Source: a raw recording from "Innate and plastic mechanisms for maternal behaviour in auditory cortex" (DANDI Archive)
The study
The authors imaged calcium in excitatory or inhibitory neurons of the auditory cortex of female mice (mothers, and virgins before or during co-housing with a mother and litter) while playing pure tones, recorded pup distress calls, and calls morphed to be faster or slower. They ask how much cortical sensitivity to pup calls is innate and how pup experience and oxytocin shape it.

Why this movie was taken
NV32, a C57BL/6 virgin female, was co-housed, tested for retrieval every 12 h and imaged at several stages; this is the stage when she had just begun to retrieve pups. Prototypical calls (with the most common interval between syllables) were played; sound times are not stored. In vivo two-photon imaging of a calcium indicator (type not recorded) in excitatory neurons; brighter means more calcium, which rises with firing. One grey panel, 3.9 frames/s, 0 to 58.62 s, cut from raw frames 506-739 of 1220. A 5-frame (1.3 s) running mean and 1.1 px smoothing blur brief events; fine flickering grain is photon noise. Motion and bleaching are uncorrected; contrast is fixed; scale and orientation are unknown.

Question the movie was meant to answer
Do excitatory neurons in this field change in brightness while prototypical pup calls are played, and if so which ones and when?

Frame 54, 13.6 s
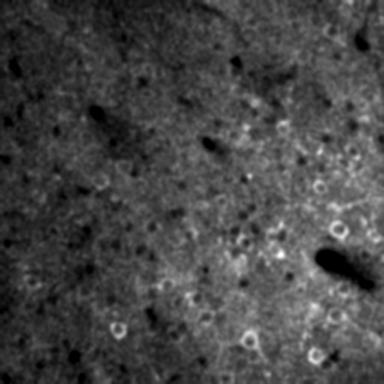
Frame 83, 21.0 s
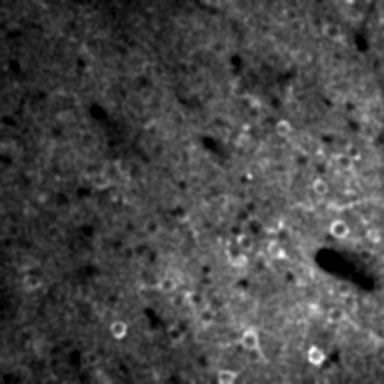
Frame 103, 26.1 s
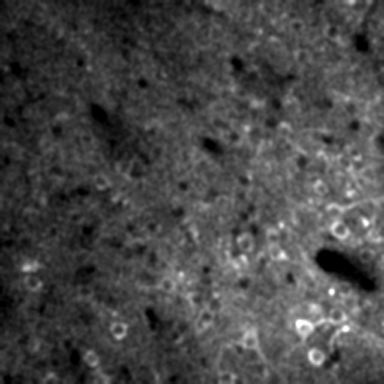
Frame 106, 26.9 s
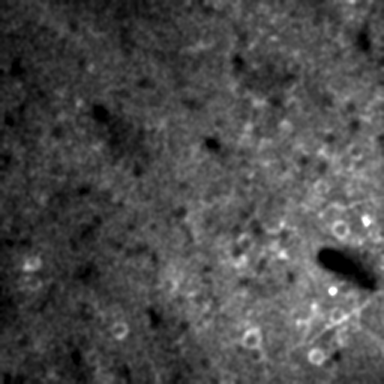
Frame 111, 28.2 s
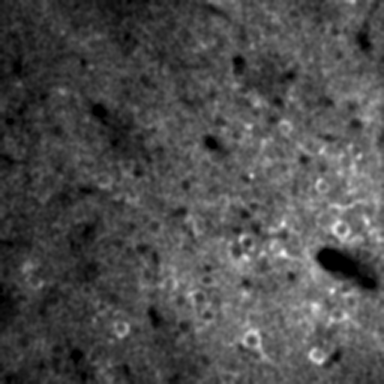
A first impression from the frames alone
Graded recruitment: the outer members of the vessel-side group join fully only in some flares. At 14.8 and 46.6-46.8 s the pair flares with the lower spot, small spots just beyond the large-vessel ring and a spot at the right edge beside the vessel. At 6.7 s the lower spot is only faint, and at 26.6-26.9 s the pair is intense while the lower spot is not evident. A core that always joins and a periphery that joins in some events could be branches of one apical tree, with transients spreading to variable extents, or a cell ensemble recruited above a threshold. The two full events look nearly alike although about 32 s apart, suggesting a reproducible pattern.

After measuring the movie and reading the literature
Vessel-side spots flare together, at varying strength
Six small spots around one blood vessel in a mouse's hearing cortex light up together in 8 of 13 flares, possibly as parts of one nerve cell, and of the two flares first read as partial, one was really complete and the other happened while the tissue had moved.

What could not be tested comes first: no z-stack, second colour or complete raw trace was available, so whether these spots belong to one neuron is inferred, and depth changes are read from image similarity. All data are from one field in one mouse.

Small spots around a large vessel brighten together. Seeding on one recovers a six-spot constellation, against at most one spot for time-shifted seeds. The first reader proposed a pair that always joins and a periphery that joins only in some events. Across this clip and a sister recording, all six join in 8 of 13 events.

Of the two events the reader called partial, one is full: at 6.7 s the image catches the rise, and under a second later every outer spot is bright. The pair is clipped at display white, so it looks maximal too early. In the other, at 26.6-26.9 s, the lower spot is really missing and the edge spot low, but the surrounding tissue matches the full-event plane at only the 4th percentile, using a reference from the other recording. Five of six spots still join. That event fits the reader's own refutation, axial displacement, as far as image similarity can show.

A threshold should make a hinged relation predict better than a straight one. In events left out of the fit it does not in any clear way. One weak event in ordinary focus, sister frame 16, lowers all six spots together.

Some measurements go the other way. In sister frame 182 the lower spot reaches .86 while one pair member reaches .30, and focus is ordinary both overall and around each spot. In main frame 153 one pair spot rises alone, weakly, in good focus. In the 48 h recording the pair once flares with little outer signal. Outer spots also pass 2 SD without the pair in a few frames. So graded amplitude shared by all is not the whole story: branch weighting or more than one cell remain possible. A fixed core is not supported, because at frame 182 an outer spot leads.

An earlier statement that spots have near-equal normalised size in full events was partly circular and is withdrawn; the held-out full event, frame 184, varies by 17%.

The probable return of the constellation 48 h later, with tones, suggests a lasting grouping. The nearest work opened, PMC6974354, already describes tuft-wide events with rare, small branch-specific ones in mouse visual cortex, and warns about movement and thresholds. What remains is one more case, not a new phenomenon. The source paper could not be opened, so it is scored low.

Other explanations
(1) Threshold recruitment from a fixed core to a periphery: about 10%. For: in-sample hinge fits were better; rec_15980866 frame 100; main 153. Against: no clear held-out advantage in 8 of 8 spot-by-movie tests; sister 182 has outer C above both pair members; outer spots sometimes exceed 2 SD without the pair.
(2) Real event-to-event weighting of branches in one tree: about 30%, compatible with the main reading. For: sister 182, in ordinary focus. Against: one large event only; no depth measurement.
(3) Several cells as an ensemble: about 25%. For: spots up to about 140 px apart, no connecting process seen, uneven events. Against: same set in all 6 full events and, probably, 48 h later.
(4) Motion lighting up always-bright structures: under 5%. Full events occur at ordinary or good plane match (37th-89th percentile, independent reference) with fast rise and decay.
The needed tests (z-stack or tracing, a second motion channel, all 1220 raw frames) could not be run.

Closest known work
Nearest: PMC6974354 (passages opened), layer 5 apical tufts in awake mouse V1. Same: widespread tuft events (sibling r .92), branch-specific events under 3% and mostly smallest in amplitude, with explicit warnings about thresholds, overlapping dendrites and movement. Differs: sparse reconstructed cells, red motion marker; here identity is inferred. Left as new: only another case, in auditory cortex of one mouse.
PMC6821494 (passages opened), motor cortex dendrites: most transients coincide with global events, local amplitude modulation not precluded; differs in 3D registration and soma/trunk reference.
PMC12121936 (passages opened): grouping ROIs of one neuron by co-activity and z-motion artefacts; in axons.
PMC7318612 (abstract only): z-motion correction. PMC8979587 (abstract only): some branches lack spike-evoked calcium entry.

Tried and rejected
CORRECTED from the first version: near-equal spot sizes in the full events (CV .06-.10) were partly built in, because main events 30 and 59 and sister 28, 97 and 212 supplied the scaling templates. Held-out events are main 9, 106, 121, 153, 184 (CV .17 at 184) and sister 2, 16 (.19), 182 (.41). Also withdrawn: the plane percentiles of a check, whose reference contained the tested events; a check takes its reference from the other movie. The claim that outer spots never flare without the pair holds only at unequal thresholds.

Other rejected steps: peak-following ROIs, where D caught neighbours; spot Q, trace overwritten by a variable-name clash; PC1 as depth proxy; in-sample hinge fit, superseded by the held-out test.

PROCESSING: the 5-frame mean blurs order and decay but acts equally on all spots, so it cannot make one spot absent; it can hide brief events. Display clipping did create the impression of a full pair early. The excerpt (234 of 1220 raw frames) limits event counts; uncorrected motion did affect frames 103-124. Call times are absent, so no link to sound was tested.

